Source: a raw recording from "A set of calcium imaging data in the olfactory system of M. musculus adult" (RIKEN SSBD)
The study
In vivo two-photon GCaMP imaging in adult mice of olfactory sensory neurons, their axon terminals in glomeruli, and mitral/tufted (M/T) cells, comparing activity under different nasal airflow conditions and during odors at several dilutions.

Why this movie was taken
It is one of a series pairing benzaldehyde or valeraldehyde with continuous or periodic airflow. This one is labelled benzaldehyde 1:100, continuous airflow (inferred from 'Bz100' and 'Con'); the odor itself may be pulsed. The signal is thought to come from M/T dendrites in glomeruli (inferred); GCaMP variant not recorded. Both panels show the same 509 x 24 µm strip, 0.66 µm per pixel. Top, gray: fluorescence, fixed contrast. Bottom: dF/F against the mean of 39-44 s: black no change, red to yellow to white increases (+30%, +80%, +150% or more), blue to cyan decreases (-25%, -50%). Frames are 0.106 s apart, each the mean of 3 scans, covering 39.0-80.8 s of an 81 s recording. Stimulus times are unknown, so the baseline may not be stimulus-free. Motion and bleaching are uncorrected, the color map is blurred by 4 µm, and detector offset is not subtracted.

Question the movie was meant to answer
Does M/T calcium signal change during a recording with benzaldehyde under continuous airflow, and if so where and when along the strip?

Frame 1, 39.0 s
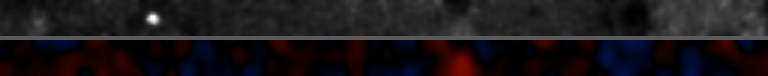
This strip crosses the olfactory bulb of a living mouse, probably its glomerular layer, where sensory axons carrying the same odorant receptor converge on mitral and tufted (M/T) dendrites. In other work, odor binding makes these axons release glutamate, and M/T tufts depolarize and admit calcium, which GCaMP reports. Periglomerular and short-axon cells inhibit both partners, so a glomerulus can be excited, suppressed or left alone. Nasal airflow delivers odor and can itself stimulate sensory neurons mechanically. Steady flow removes the breathing-like rhythm, so the experiment asks whether benzaldehyde still moves M/T calcium, and where.

The dendrites now appear to be near rest: dim neuropil fills most of the strip, and changes are weak and scattered in both directions. One patch about 15-20 µm wide, beside a dark gap, sits roughly 20-30% above its mean. It could be spontaneous dendritic activity, or slight tissue motion at that edge. The brighter neuropil near one end may belong to a glomerulus with denser labelled dendrites, and the dark gaps are probably vessels or unlabelled cells. A compact spot about 9 µm across is very bright but unchanged, so brightness alone does not show activity. This frame lies inside the baseline window, so "rest" is only relative.

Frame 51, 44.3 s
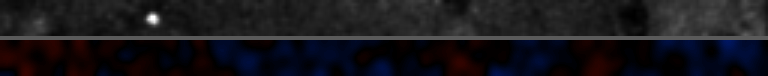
The M/T dendrites stay near their resting calcium level, with no sustained response anywhere along the strip. The patch beside the dark gap is the least stable structure: it drops to slightly below its mean by 39.5 s, is raised again at 40.0 s, lies mostly below its mean from about 41 s, and is slightly above it now. Its swings reach about 10-15%, while broad neuropil varies by only 1-3%. The compact spot moves by less than 0.1 µm, so lateral movement of the whole tissue is unlikely. Spontaneous calcium in a small dendritic structure, or local pulsation of the presumed vessel beside it, remains possible.

Weak rises of about 5% also pass through broader neuropil: a stretch of about 100 µm near 40.8 s, gone by 41.3 s, and the brighter end region near 40.6 s and more weakly near 43.5 s. Their glomerulus-like extent could reflect shared spontaneous input to dendrites of one tuft, but they barely exceed the background flicker. Nearly all of this falls inside the baseline window, so it mainly sets the fluctuation that any odor response must exceed.

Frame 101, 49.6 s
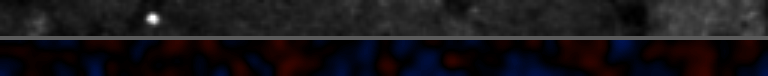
The M/T dendrites still show no sustained calcium response, although this interval lies almost wholly after the baseline window. Weak rises and dips, mostly within 5% when averaged over a territory, change place and sign within about a second. If benzaldehyde has already arrived, it has not measurably recruited or suppressed these dendrites; it may equally not have been delivered yet. No territory follows the 0.6 s rhythm that artificial sniffs impose on the same strip under periodic airflow, and most clearly on the brighter end region, so steady flow has removed that pacing as intended.

The end region, about 80 µm wide, fluctuates most coherently: it is about 4-5% below its mean near 45.2, 47.0 and 48.8 s and near or slightly above it at 46.1, 47.8 s and now. These swings last a few tenths of a second and are not shared by other territories, so detection noise or movement of the whole tissue explains them poorly. Irregular spontaneous or airflow-driven input to one glomerulus fits better, though a local focus change is not excluded. The patch beside the dark gap also keeps changing sign, without a lasting rise.

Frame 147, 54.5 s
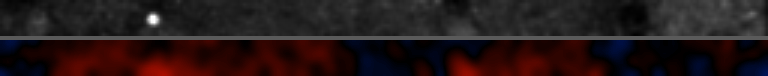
The M/T dendrites now show their first broad, coherent calcium rise, which could be the start of a benzaldehyde response. Until 54.4 s there is only the earlier flicker, including a stretch of about 100 µm that rises by about 6% near 50.5 s and is gone by 51.2 s. By 54.5 s, two zones about 190 and 100 µm wide have risen together, on average by only about 6-8%, with stronger spots of 10-20%. About 60 µm of neuropil between them and the brighter end region stay near their means.

This pattern suggests excitation of selected glomeruli, probably by glutamate from sensory axons, while the spared areas receive too little input so far or are held down by local inhibition. The sparing also argues against a uniform brightness change. The strongest points, beside the compact spot and the dark gap, are less trustworthy because slight movement would exaggerate them. With stimulus timing unknown, a spontaneous or airflow-driven event remains possible; persistence would strengthen the odor explanation.

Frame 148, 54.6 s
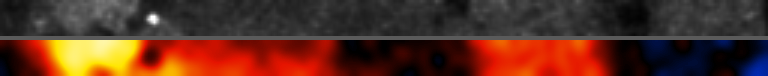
The M/T dendrites have gone from a weak shared rise to a strong, spatially divided calcium response within a single 0.1 s step. The zone that looked about 190 µm wide now splits in two: roughly 60 µm of neuropil before the compact spot jumps to about 80-120% above baseline and brightens visibly in the raw fluorescence, while the next 125 µm or so reaches only about 30%. The separate zone beyond the dark gap, about 90 µm wide, rises to about 30-40%.

Such sharp borders suggest neighbouring glomeruli with different drive, probably from axons whose receptors differ in benzaldehyde sensitivity. Their simultaneous rise fits a burst of common sensory input opening glutamate receptors and calcium channels across each tuft. The compact spot barely changes, so movement or a brightness shift is now an unlikely cause. The brighter end region dips slightly, as it did before, so inhibition there is unproven. Odor onset is the likeliest trigger, though its timing is unrecorded.

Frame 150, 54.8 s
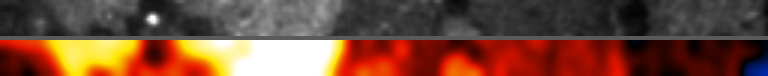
A second glomerulus-like territory is now strongly recruited, about 0.1 s after its neighbour. The M/T dendrites beyond the compact spot, which stood near 30%, exceed 100% across much of their territory at 54.7 s. At 54.8 s a core roughly 75 µm wide passes 150%, with matching brightening in raw fluorescence. The first territory is just past its peak at about 80%, so my earlier reading of weaker drive in the second was wrong: its dendrites rose later, then higher. Their axons probably began firing slightly later or more gradually, though delayed local excitation could also contribute.

The sharp far border suggests the edge of one tuft. Neuropil beyond it, previously spared, rises by roughly 15-25%, which could be weak recruitment or out-of-focus light. The zone past the dark gap slips smoothly from about 35% to 20%, as expected when calcium clears after one brief volley. A patch at the gap's edge brightens at the same time. The repeat benzaldehyde recording shows the same opposite changes at the same moment, so a chance shift in focus is an unlikely cause.

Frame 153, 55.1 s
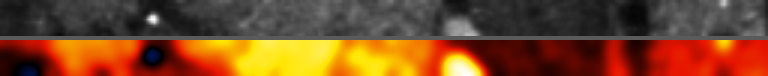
The response spreads to further M/T territories while the earliest ones already decline. At 54.9 s the roughly 60 µm of neuropil beyond the second territory's sharp border jumps from about 25% to 60-90%, so its weak rise in my last note was early recruitment of probably a third glomerulus. The patch at the dark gap strengthens next, peaking at 55.0 s above 120% on average and holding. Its compact, rounded outline in raw fluorescence suggests a tufted cell body or a small piece of another tuft, and a rise this large makes movement alone unlikely. The brighter end region climbs from baseline to about 30%, arguing against inhibition there.

Meanwhile the first territory falls to about 45% and the second from near 150% to about 80%. The first territory's smooth halving within about 0.4 s is as fast as calcium and GCaMP could clear, so its volley of input has probably simply ended; active inhibition is not required. The roughly 90 µm zone past the gap fades to about 10%, so this is not a continuous wave: each glomerulus seems to have its own latency and duration, as glutamate imaging on M/T dendrites found for single odorants (PMC8059884).

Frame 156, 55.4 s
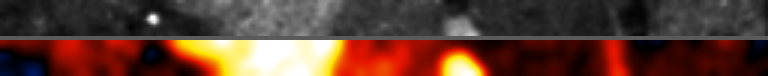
The M/T dendrites of the second territory fire a second calcium burst while the first territory keeps declining. Their signal slips to about 65% at 55.2 s, then within 0.1 s climbs back well above 100%, and by 55.4 s part of the core again exceeds 150% with clear brightening in the raw fluorescence. That rebound fits a second pulse of sensory input rather than recovery from adaptation. The 0.6 s between its two peaks equals the artificial-sniff interval used elsewhere in this series, so pulsed odor delivery is a likely pacemaker, although one repeat cannot exclude a circuit rhythm.

The rise stops sharply at the third territory, which drops from 60-90% to about 27%, supporting separate glomeruli with separate inputs. The first territory falls to about 17% without a rebound, so its axons answer the first pulse only, or its dendrites are held down at the second. The brighter end region returns almost to baseline, so its recruitment was brief. The compact patch at the dark gap stays near 115-120% on average, sustained rather than bursting, while a thin process beside the farther dark gap rises by about 25% in step with the second territory.

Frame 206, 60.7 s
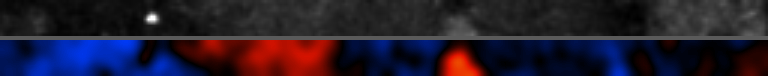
The M/T dendrites of the second territory fire a regular train of calcium bursts, while the first territory becomes suppressed. After its first two bursts the second peaks eight more times, about every 0.6 s, the last at 60.4 s. Peaks shrink from about 125% to 67% and troughs from 54% to 30%, so each pulse excites the dendrites less and the calcium between pulses also falls. Receptor adaptation, depressing transmitter release or growing inhibition could each cause this. The third territory pulses in near step by about 15-30% from a base near zero, the patch at the dark gap swings between about 80-105% and 40-65%, and the end region follows weakly. Because this beat appears with the response and matches the series' artificial-sniff interval, odor is probably arriving in pulses within the steady airflow.

The first territory does not join. Its single volley fades, its dendrites cross below their mean by about 55.9 s, and they settle about 15% down. In both valeraldehyde recordings the same territory pulses throughout, so its silence here depends on the odor. Inhibition by interneurons could cause it; so could sensory axons that fall silent, which other work found to accompany nearly all M/T suppression (PMC8059884).

Now the second territory falls to about 17%, its lowest level since onset.

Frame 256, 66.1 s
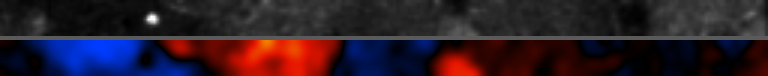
The M/T dendrites lose their paced bursts, and the second territory continues with a weaker, irregular excitation. No further burst follows the one at 60.4 s: the second falls to about 6-8% by 61.1 s, and the third undershoots to 8-10% below its mean. The patch at the dark gap shows one last small peak near 61.0 s, then drops to about 30%. In the other recordings of this series, with either odor, the strong response also ends near 60.5-61 s, so this is probably the end of a roughly 6 s odor delivery.

The second territory then recovers to about 15-25% and swings slowly, from about 13% near 64.2 s to 33-36% at 65.2 and 66.1 s, with a brighter thin process in its core, probably a dendritic branch. This cannot be leftover GCaMP signal, because it rises again after the fall. Valeraldehyde leaves the same territory much nearer rest, so the after-activity depends on the odor: benzaldehyde or a product of it may linger in the mucus, or local circuits may sustain firing.

The first territory stays about 17% below its mean, as it does in the repeat benzaldehyde recording but not with valeraldehyde. That makes focus drift an unlikely main cause of its deficit. The probable tuft past the dark gap swells weakly, to about 8% near 65.9 s.

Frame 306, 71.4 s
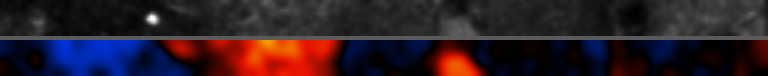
The M/T dendrites hold the divided state, with the second territory persistently excited and the first suppressed. The second territory fluctuates irregularly around 20-40%, weakens near 69.6 s, peaks near 40% at 70.5 s, brightening in raw fluorescence, and is back to 20-25% on average now. Activity that renews itself about 10 s after the paced bursts ended cannot be leftover GCaMP signal. Its sensory axons probably still release glutamate to lingering odor, or local circuits sustain its firing. Other work also found glutamate signals on M/T dendrites that outlast an odor and return only slowly (PMC8059884).

The first territory stays about 17% down, steady through these swings. If the second territory's activity inhibits it through interneurons, that inhibition does not follow each swing; a maintained loss of its own sensory drive would look the same and explains the steadiness more simply. Tissue displacement stays below about 0.7 µm, too little to darken a whole territory by lateral shift.

The patch at the dark gap does not join the 70.5 s rise but strengthens to about 40-50% now, as the second territory eases, so the two probably have separate drive and do not share a common movement. The third territory stays slightly below baseline.

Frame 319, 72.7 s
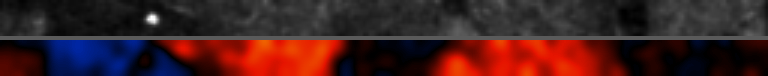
The M/T dendrites past the dark gap, probably a fourth glomerulus, are abruptly recruited while the earlier territories keep their divided state. This roughly 90 µm zone stays near its mean until about 71.8 s and lifts slowly to about 10% at 72.3-72.6 s. By 72.7 s it jumps to about 30% on average, with parts near 50%, and brightens in the raw fluorescence.

Such a fast, shared rise fits a synchronous burst of input to one tuft. The same zone rose by a similar amount at 54.6 s, so it is recruited repeatedly as a block. The second territory stays around 20-30%. The first, long suppressed, lifts in the same instant from about 17% to 10% below its mean, and the far dim end of the strip rises by about 5%. A weak component is therefore shared by distant territories, which points to a common event in the nose rather than a spontaneous burst in one glomerulus. The patch at the gap is near 35% and changes little.

Without bursts in the second and third territories, this does not repeat the first response. The repeat recording shows a burst at the same time, so it is locked to the protocol, and a change in airflow is the likeliest trigger.

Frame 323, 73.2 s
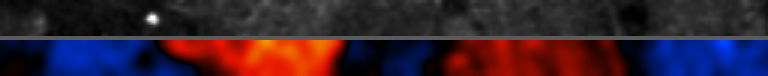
The M/T dendrites of the brighter end region abruptly lose calcium as the fourth territory's brief burst ends, most likely because the nasal airflow has stopped or dropped. The fourth peaks near 36% on average at 72.8 s and falls to about 16% by 73.2 s, so its burst is a transient volley rather than lasting drive. The first territory's small lift peaks with it, at about 8% below its mean, and is gone now.

The end region slides from just above its mean at 72.6 s to 5% below at 72.8 s and about 15% below now, dimming in raw fluorescence. Under periodic airflow the same region loses its 0.6 s rhythm at this moment of the recording and darkens, and with valeraldehyde it falls in the same way although the fourth territory does not burst first. Lateral inhibition from the fourth is therefore not needed. Loss of tonic, airflow-driven input from mechanosensitive axons fits best: elsewhere, plugging a nostril lowers the basal calcium of glomeruli (PMC13116878). Without a flow record this remains an inference.

The second territory dips to about 20% at 72.9 s, then recovers to about 35%, so its excitation does not depend on this input.

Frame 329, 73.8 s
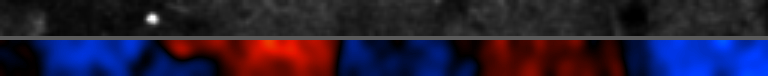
The brighter end region's M/T dendrites settle to a new, lower calcium level. They have fallen to about 21% below their mean, and the fall is already slowing. A fall that flattens within about a second looks like dendrites coming to rest after tonic drive is withdrawn, with GCaMP clearing over several hundred milliseconds. The fourth territory meanwhile fades to about 6-10%, so the suppression outlives its burst. Inhibition that persists after excitation remains possible, but lost airflow-driven input explains both the speed and the persistence with fewer assumptions.

The third territory slips to about 8% below its mean. The patch at the dark gap falls from about 15% to slightly below its mean by 73.7-73.8 s, ending the excess it had kept through much of the response, so part of its lasting activity may also have depended on airflow. The second territory fluctuates around 25-35% until 73.6 s, then eases to about 20%, mainly on its flank toward the compact spot.

The first territory stays about 16% down and does not join this decline, so a uniform brightness loss is unlikely.

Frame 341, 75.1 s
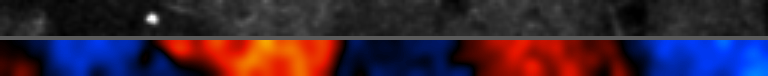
The M/T dendrites of the second and fourth territories are excited again, while the end region stays at its new low level. The second territory first sags to about 12% at 73.9-74.0 s, climbs to about 30% by 74.2 s, and averages about 40% now, with its processes brightening in the raw fluorescence. Its excitation therefore survives the probable loss of airflow, which leaves lingering odor or sustained local firing as likely sources.

The fourth holds near 10-15% until 74.2 s, then rises gradually to 20-25%. This slow climb, unlike its abrupt burst at 72.7 s, suggests less synchronous sensory input or release from inhibition. The same territory also brightens after this transition in the valeraldehyde recordings, so at least part of the rise follows the airflow change rather than benzaldehyde. Release from inhibition that steady flow had maintained is a reasonable guess.

The end region stays about 21% down whether the fourth is quiet or active, so its suppression is not simple lateral inhibition by that neighbour. Its fine texture stays in place and recognizable, so a local focus drift is also a poor explanation. The first territory remains about 16% down and the third slightly below its mean.

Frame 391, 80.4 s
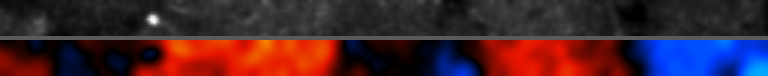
The first territory's M/T dendrites gradually lose their long suppression, while the second and fourth stay excited. The first is still about 16% down near 75.5 s, eases to about 13% by 77 s, 10% by 78.6 s and 5% by 79.5 s, and is near its mean now, about 24 s after it first dipped. The second stays at about 20-45% throughout, so ongoing inhibition driven by its activity becomes a less likely cause. The recovery begins only after the probable airflow change, and the repeat recording shows it too, so fading inhibition or returning tonic input fits better than a chance reversal of focus drift.

The rise extends beyond the first territory: neuropil around the compact spot climbs to about 10% above its mean, and the second territory's flank toward it from about 10% to nearly 30%. Adjoining dendrites are thus gaining calcium together.

The fourth territory climbs to about 38% at 75.9 s, then declines slowly to about 20-25%, so sustained drive now replaces its earlier brief burst. The second eases as the fourth peaks, but that opposition does not persist. The end region deepens slightly to about 26% down, and the patch at the dark gap falls to about 15-20% below its mean.

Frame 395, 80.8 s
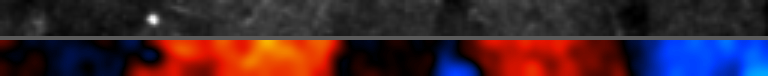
The M/T dendrites end the recording still divided, with the second and fourth territories excited and the end region suppressed. The second territory's core strengthens from about 33% to 45% on average over the last 0.2 s, brightening slightly in the raw fluorescence; this is within its earlier swings and probably reflects renewed sensory or local drive. The fourth holds near 23%, the end region about 26% down, the patch at the dark gap 15-20% down, and the third sits near its mean.

The first territory stays only 2-4% below its mean, so its recovery has held.

Across the movie, M/T calcium clearly changes: weak flicker gives way near 54.5 s to about 6 s of bursts paced at 0.6 s, then to glomerulus-specific excitation and suppression, and a second abrupt reorganization follows near 72.7 s. Benzaldehyde is the likeliest cause of the first change, because its spatial pattern and aftereffects differ from those of valeraldehyde at the same time. The second change occurs with either odor and probably reflects the end of airflow. Stimulus times are not recorded, so both assignments remain inferences.

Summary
In the olfactory bulb, sensory axons sharing a receptor excite M/T dendrites within one glomerulus, while local interneurons can inhibit both. From 39.0 to 54.4 s the territories varied by only a few percent, apart from an unstable patch at the dark gap. A weak rise at 54.5 s became strong by 54.6 s. The first territory reached about 90%, and the core of the second exceeded 150% by 54.8 s. The third and the patch followed at 54.9-55.0 s. The second then fired ten bursts in all, about 0.6 s apart, shrinking from 144% to 67%. The third and the patch pulsed with it, and the end region weakly. The beat stopped after 60.4 s. Pulsed odor delivery lasting about 6 s fits this best.

The first territory answered only once, fell below its mean by about 55.9 s, stayed about 17% down, and recovered gradually from about 76 s. The second kept an irregular excitation of about 10-45% to the end. Near 72.7 s the fourth territory burst, the first lifted briefly, and the end region fell within about a second to about 21% below its mean. The fourth then stayed active from about 75 s.

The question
Yes, M/T calcium changes, at two moments. The near-rest state at 39.0 s gives way to strong, sharply bordered excitation at 54.6 s, in the first, second and fourth territories. By 60.7 s the paced excitation is ending and the first territory is suppressed. At 73.2 and 80.8 s the second and fourth are excited and the end region is reduced.

Benzaldehyde is the likeliest cause of the first change. The repeat recording has the same timing and pattern, and valeraldehyde at nearly the same time gives a different pattern: the first territory pulses without lasting suppression, and the second returns much nearer rest. The change near 72.7 s occurs with both odors, and under periodic airflow the 0.6 s rhythm stops then, so it probably marks the end of airflow. No stimulus log or odor-free trial was available, so both remain inferences. Tissue shifts stayed within about 0.7 µm and the decreases recurred across recordings, making focus drift an unlikely main cause.

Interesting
1. Neighbouring territories differ in timing: the second peaked about 0.1-0.2 s after the first, here and in the repeat, but not in the valeraldehyde recording compared frame by frame. The first answered one pulse while the second followed all ten. Receptor sensitivity, adaptation or local circuits could set this. I am confident of the difference, not of its cause. Axon imaging during timed pulses at several dilutions would test it.

2. The first territory went from strong excitation to a deficit of about 17% lasting over 20 s, with benzaldehyde only. It could reflect prolonged inhibition or silenced sensory input; in other work M/T suppression was nearly always accompanied by reduced glutamate (PMC8059884). Confidence in a biological cause is high, in which one low. Glutamate imaging on the same dendrites and local block of GABA receptors would separate them.

3. The second territory stayed active for about 20 s after the paced bursts, even after airflow probably stopped, while the end region lost calcium at that stop. The first suggests lingering odor or reverberating circuits, the second a tonic drive from airflow; elsewhere, plugging a nostril lowers basal glomerular calcium (PMC13116878). Recording odor concentration and airflow, with odor-free trials that stop the flow, would test both.

